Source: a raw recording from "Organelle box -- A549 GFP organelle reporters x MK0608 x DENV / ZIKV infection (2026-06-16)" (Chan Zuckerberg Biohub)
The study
Live human A549 lung adenocarcinoma cells carrying one GFP organelle marker and one mCherry virus reporter were filmed with or without dengue or Zika virus, and with MK-0608, an inhibitor of viral genome replication, or its solvent DMSO.

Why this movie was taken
It is one of 16 fields of the dengue plus DMSO condition for this marker; uninfected and MK-0608 wells are the comparisons. Fields of one well may overlap and are not independent replicates. Top left: GFP-SEC61B (endoplasmic reticulum). Top right: label-free phase, one plane. Bottom left: mCherry pAL40, a dengue infection sensor; from general knowledge, not the record, such sensors are ER-anchored and move to the nucleus when cut by the viral protease. Bottom right: merge, GFP green, mCherry magenta. Spinning-disk confocal, 0.353 µm per pixel. Four frames, 0, 6, 12 and 18 h after the first; filming began a few hours after virus addition, dose not given. Cells can move, divide or detach unseen between frames. GFP is a maximum projection that may miss part of the cell depth; gamma is 0.7, bright parts can saturate, and bleaching, drift and focus are uncorrected.

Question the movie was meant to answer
Do the distribution of the sensor and the appearance of the ER marker change over 18 h in dengue-exposed, vehicle-treated cells, and if so when and in which cells?

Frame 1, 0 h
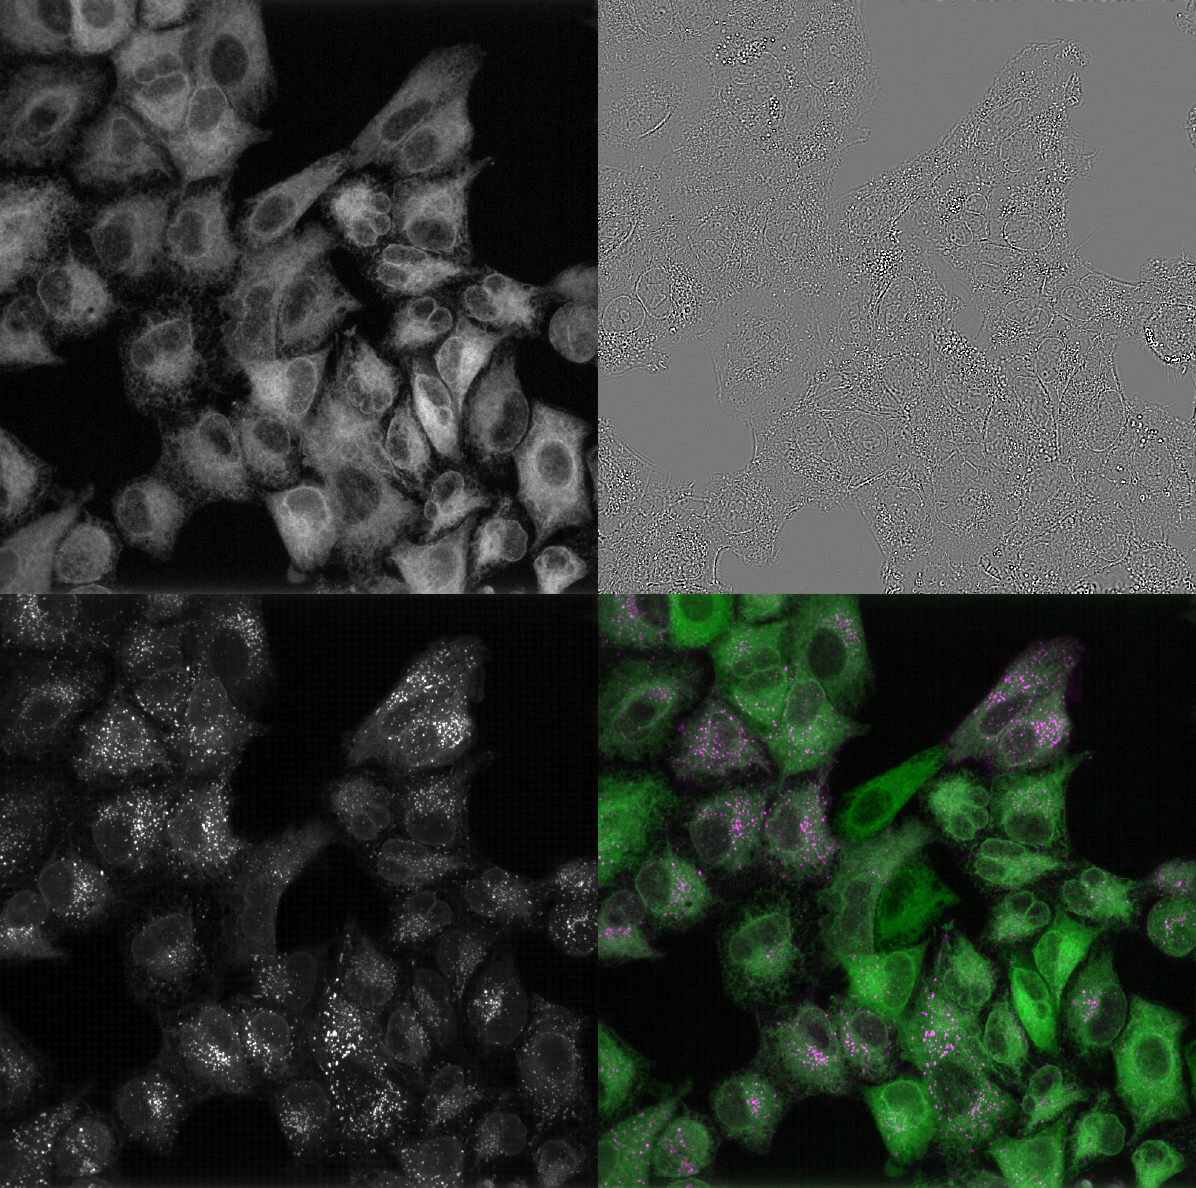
These A549 cells, lung epithelial tumour cells growing in loose islands, provide the membrane that dengue virus needs. From other work, the viral RNA is translated at the ER, the protease NS2B-NS3 cuts the polyprotein there, and the virus folds ER membrane into replication compartments. SEC61B, a translocon subunit, shows that membrane. The sensor should report the protease: anchored at the ER while intact, nuclear once cut. DMSO leaves replication unblocked, so the movie tests which cells reach detectable protease activity, and whether their ER changes.

At this point, a few hours after virus addition, no cell shows clear sensor release. The ER looks ordinary, with a SEC61B mesh thinning toward the cell edges and a continuous nuclear envelope, including around several lobed nuclei. The sensor gives a faint ER-like haze and nuclear rim, and no nucleus is clearly filled. Its bright cytoplasmic puncta, often clustered beside the nucleus, are probably mCherry accumulated in lysosomes or aggregates rather than viral structures. Infection may still be present below the protease level needed for a visible shift.

Sensor expression varies: the spindle-shaped cell below the protruding pair and a cell near the island's centre have SEC61B but almost no mCherry, so they could become infected without reporting it.

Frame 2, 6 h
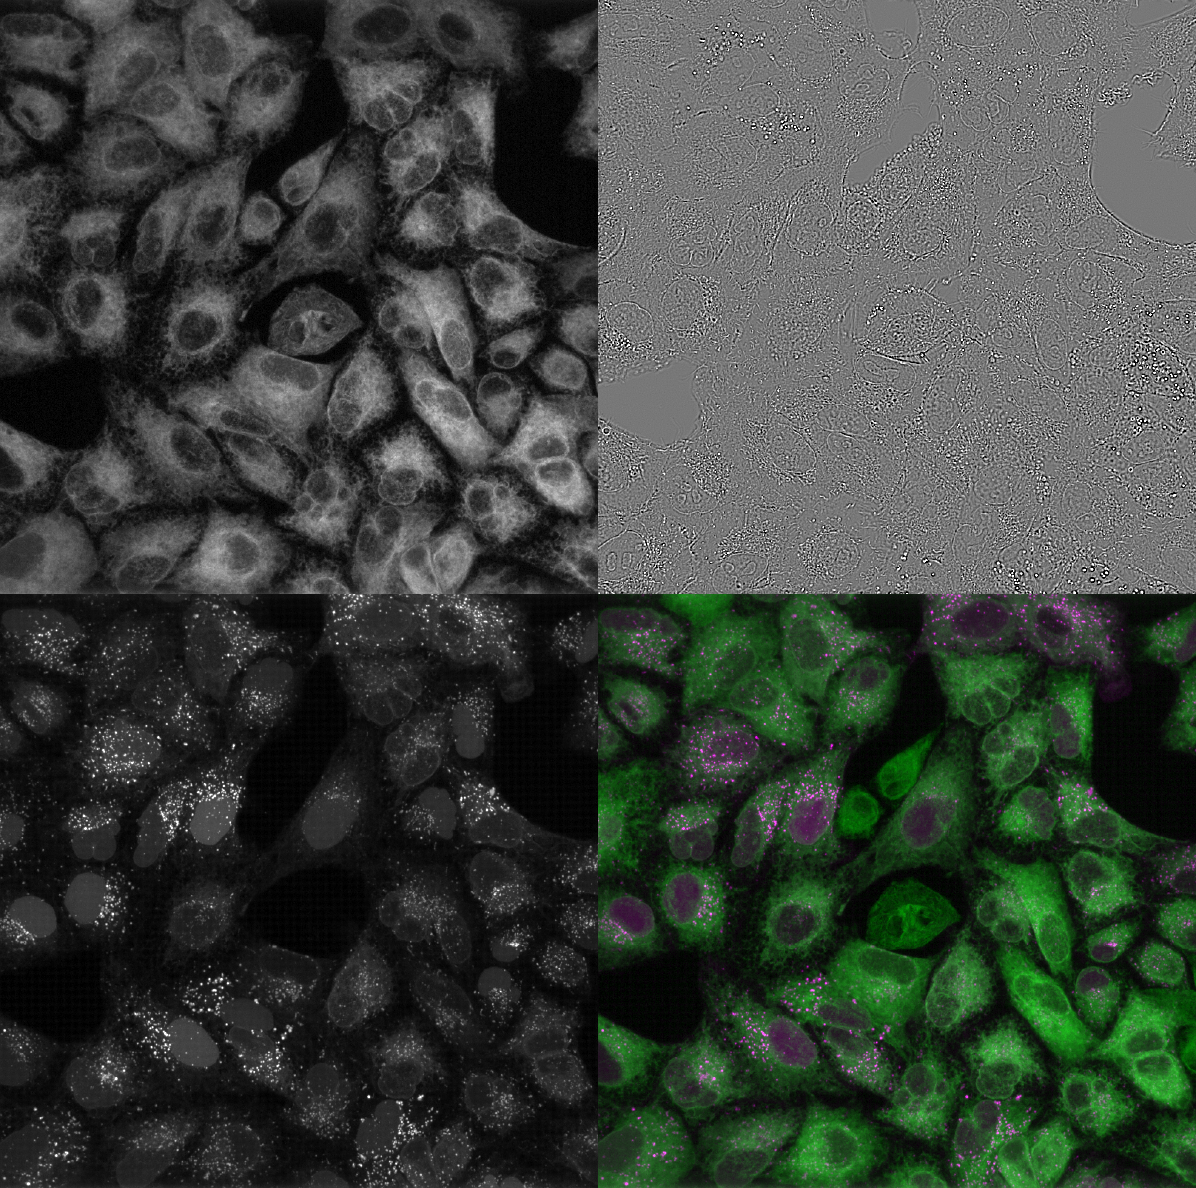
Dengue protease has probably become active enough to report in a subset of cells: at least a dozen nuclei are now evenly filled with mCherry, some strongly and others faintly, where none was at 0 h. Cut sensor would leave the ER and be imported like this. Neighbours, including several with lobed nuclei, still show only a haze and nuclear rim, so cells are crossing the threshold at different times, perhaps because of uneven viral entry, replication or sensor level. Cytoplasmic puncta persist beside filled nuclei, which fits a separate mCherry pool.

The ER has not clearly followed. Most cells with filled nuclei keep an ordinary SEC61B mesh and envelope, so sensor release precedes any ER remodelling visible here. The sensor-poor central cell looks different for another reason: it is probably in mitosis. It has drawn in from its neighbours, and instead of one nucleus it has two ER-poor pockets separated by bright ER folds. In other mitotic human cells the nuclear envelope breaks down and SEC61B membrane is packed outside a spindle zone that is largely free of it (PMC9066052). Its folded ER is therefore not good evidence of infection or stress.

Two small sensor-poor cells now lie near the former spindle cell's place, probably daughters of an unseen division.

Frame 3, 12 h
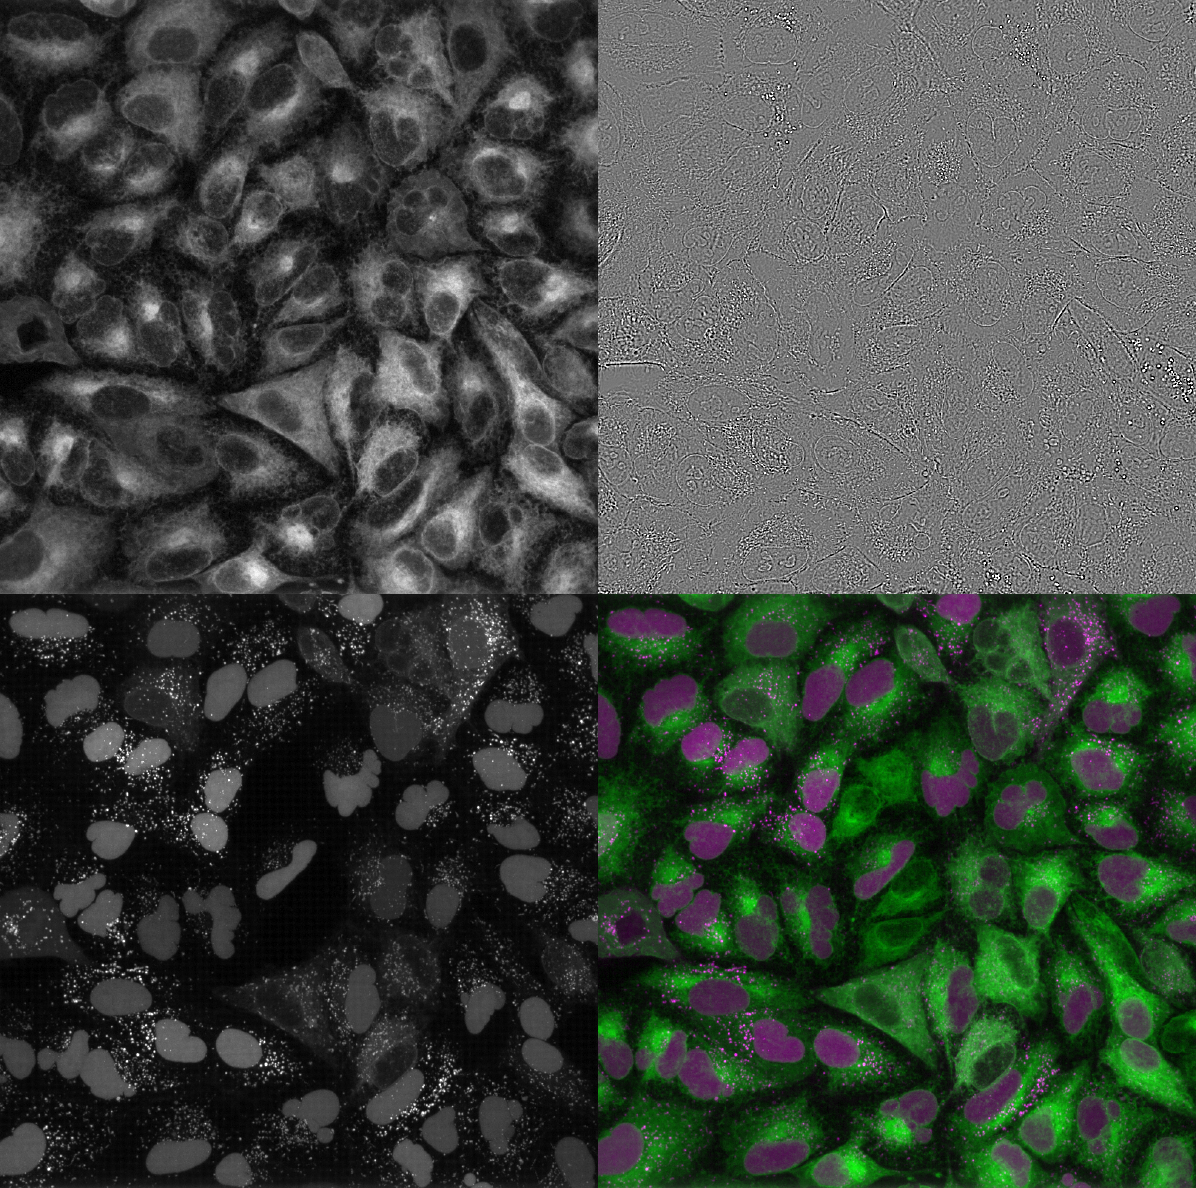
Dengue protease activity now appears widespread: about 40 nuclei, lobed ones included, are evenly filled with mCherry, against at least a dozen at 6 h. The same cells have largely lost their cytoplasmic haze, as expected if the ER-anchored pool is being cut and imported. Their puncta remain, again suggesting a separate pool. A dividing cell at the field's edge supports release: its SEC61B is excluded from the spindle region, yet mCherry spreads through it, as soluble sensor should once the nuclear envelope opens.

The ER has now followed. In many cells with filled nuclei, SEC61B is concentrated in a dense patch or crescent against one side of the nucleus, with a thinner mesh around it. In other work, dengue and Zika gather ER into perinuclear replication compartments (PMC10754076), a likely cause here, although ER stress or local cell thickening could contribute. Cells still holding sensor in the cytoplasm, such as the triangular cell below the centre and a few near the top, keep a more even ER, linking the patch to protease activity. The link is incomplete: some filled cells lack a patch, and a sensor-poor cell has one, so it may be infected without reporting.

Where the sensor-poor central cell was probably dividing at 6 h, two sensor-poor cells now lie side by side, probably its daughters, with mostly ordinary ER.

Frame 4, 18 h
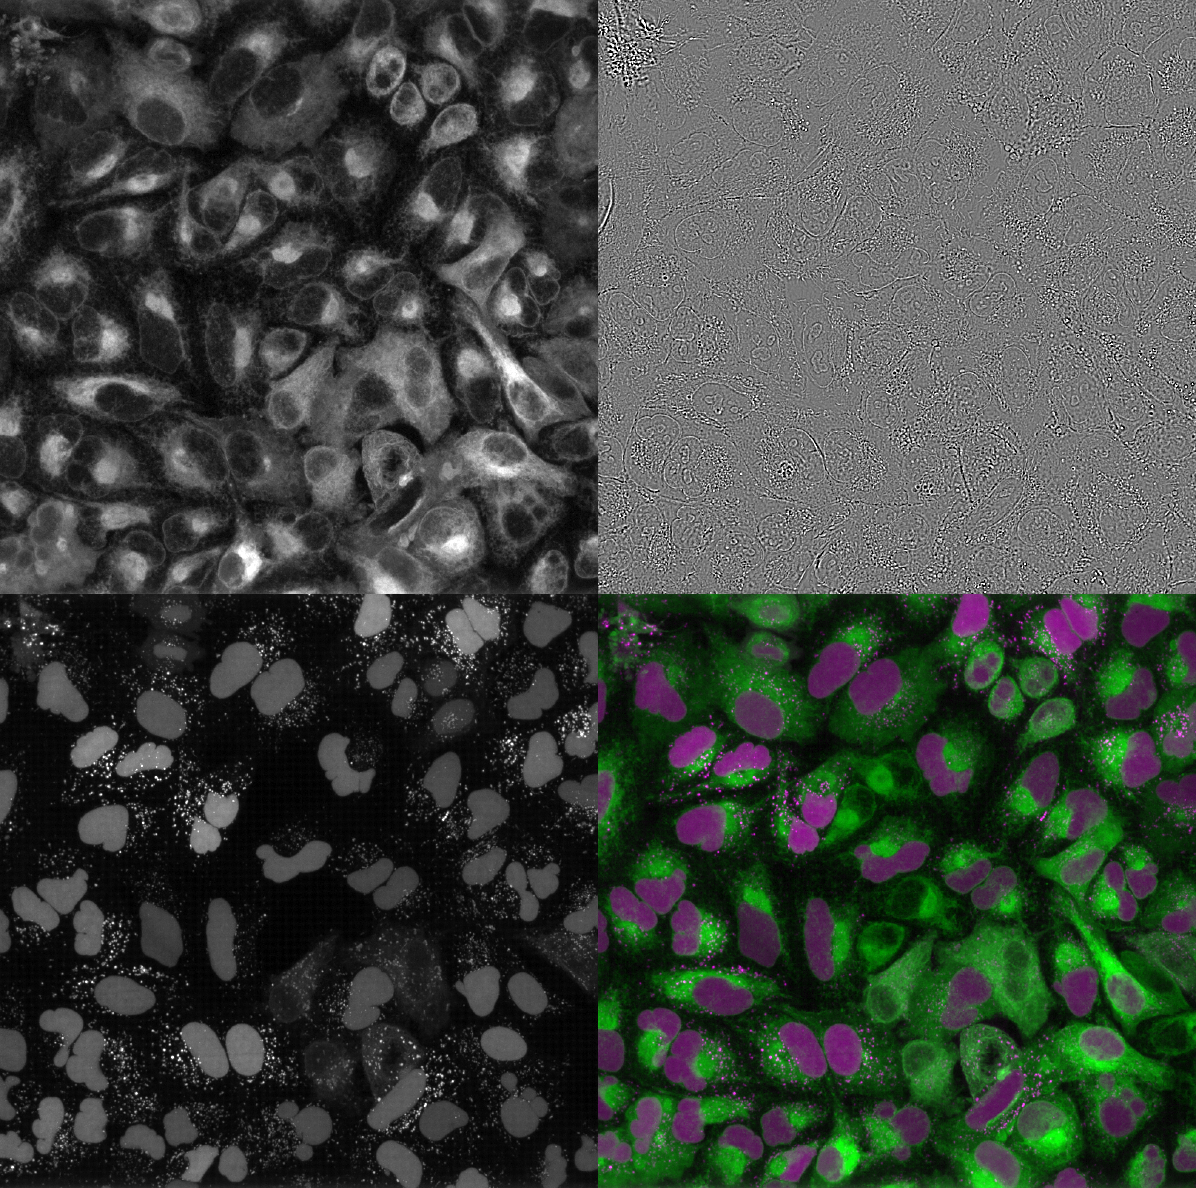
Dengue-driven ER reorganisation has probably advanced. In many cells with mCherry-filled nuclei, the diffuse SEC61B crescents of 12 h are now compact, bright masses, often pressed into a nuclear concavity, with sparse ER beyond. ER membrane is probably being packed beside the nucleus as viral proteins accumulate. Sensor release preceded this by hours and now includes nearly all cells that carry the sensor.

The remaining cells support the link: several below the centre keep cytoplasmic sensor and an even ER. One of them is probably in mitosis, and mCherry is excluded from its spindle region together with SEC61B, so its sensor is still membrane-bound. The sensor-poor pairs near the centre, probably sisters, now have dense ER on one side of the nucleus, strengthening the suspicion that they are infected but cannot report it. Yet a few broad cells have filled nuclei and no patch, so protease activity does not predict ER state alone.

Infected cells can probably still divide: near the top, two cells face each other with flat, parallel nuclei full of mCherry and more of it in the cytoplasm, as expected of new daughters re-importing cut sensor. Small rounded cells nearby may also be daughters. A granular, fragmented cell in the upper corner is probably dying, but its cause is unknown. Crowding alone is an unlikely cause of the ER masses, because equally crowded uninfected fields at 18 h lack both widespread masses and filled nuclei.

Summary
Dengue virus replicates on ER membrane, and these A549 cells report two aspects of infection: the sensor should show viral protease activity, and SEC61B shows the ER. At 0 h, no nucleus was clearly filled with mCherry and the ER formed an ordinary mesh. By 6 h, at least a dozen nuclei had filled, probably because protease had cut the ER-anchored sensor and freed it for import; the ER in most of those cells still looked normal. By 12 h, about 40 nuclei were filled and the cytoplasmic haze had faded, while SEC61B had gathered into dense patches beside many nuclei. By 18 h, about 55 nuclei were filled, nearly all cells carrying sensor had released it, and many patches were compact masses with sparse ER beyond. This order fits viral proteins first reaching a detectable protease level, then accumulating enough to reorganise membrane; a similar reporter in other dengue-infected cells also linked nuclear sensor to stronger perinuclear ER signal (PMC9640912). Cells still moved, closed most gaps and divided, probably including infected ones; one granular cell was probably dying at 18 h.

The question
Yes, both change. The sensor shifts to the nucleus in a subset by 6 h and in most cells by 12 h. The ER changes by 12 h and more strongly by 18 h, mainly in cells with filled nuclei; cells retaining cytoplasmic sensor keep a more even ER. Exceptions are filled cells without a patch and sensor-poor cells with one.

The comparisons point to infection. Two fields of one uninfected well show no comparable sensor shift or spread of ER masses over 18 h. In two fields of one MK-0608 well, sensor release came later, mostly between 12 and 18 h, and most filled cells had little ER packing at 18 h. So the drug delayed release rather than abolishing it, and the ER change depends on replication or simply comes later. Another dengue plus DMSO field repeated the sequence. The six-hour gaps prevent reliable tracking of most cells, so the order rests mainly on population snapshots, and each comparison comes from a single well.

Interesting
Cells retaining cytoplasmic sensor lie close together below the centre at 12 and 18 h. Others near the top at 12 h were gone by 18 h, when most nuclei there were filled, so some retainers are probably just late. The lasting group may be related cells with low susceptibility, share an interferon response, or have escaped infection. Lineage tracking, dsRNA staining and blocking interferon signalling with ruxolitinib would test this.

Dense ER often sits in a nuclear concavity. Lobed nuclei were already present at 0 h and in uninfected cells, so ER packing need not have made the lobes. Membrane may gather at the centrosome, which often lies in such hollows, but Zika ER clusters still moved to the nucleus when microtubules were disrupted with nocodazole (PMC10754076), so microtubule transport may not be the cause. I am moderately sure of the position, not of the mechanism. Centrosome and NS4B staining with electron microscopy would help.

Dividing cells offer a second test of the sensor. Once the nuclear envelope opens, cut mCherry should fill the spindle region, whereas intact sensor should be excluded with the ER. One dividing cell of each kind appears here, at 12 and 18 h. The reading is probable but rests on very few cells; DNA staining and a cleavage-resistant sensor would check it.

Some broad cells have filled nuclei but no ER mass at 18 h. They may be infected later, have lower viral load, or be too flat for membrane to look dense in projection. My confidence in the explanation is low. Faster tracking, three-dimensional ER volumes and viral RNA measurements per cell could separate these.

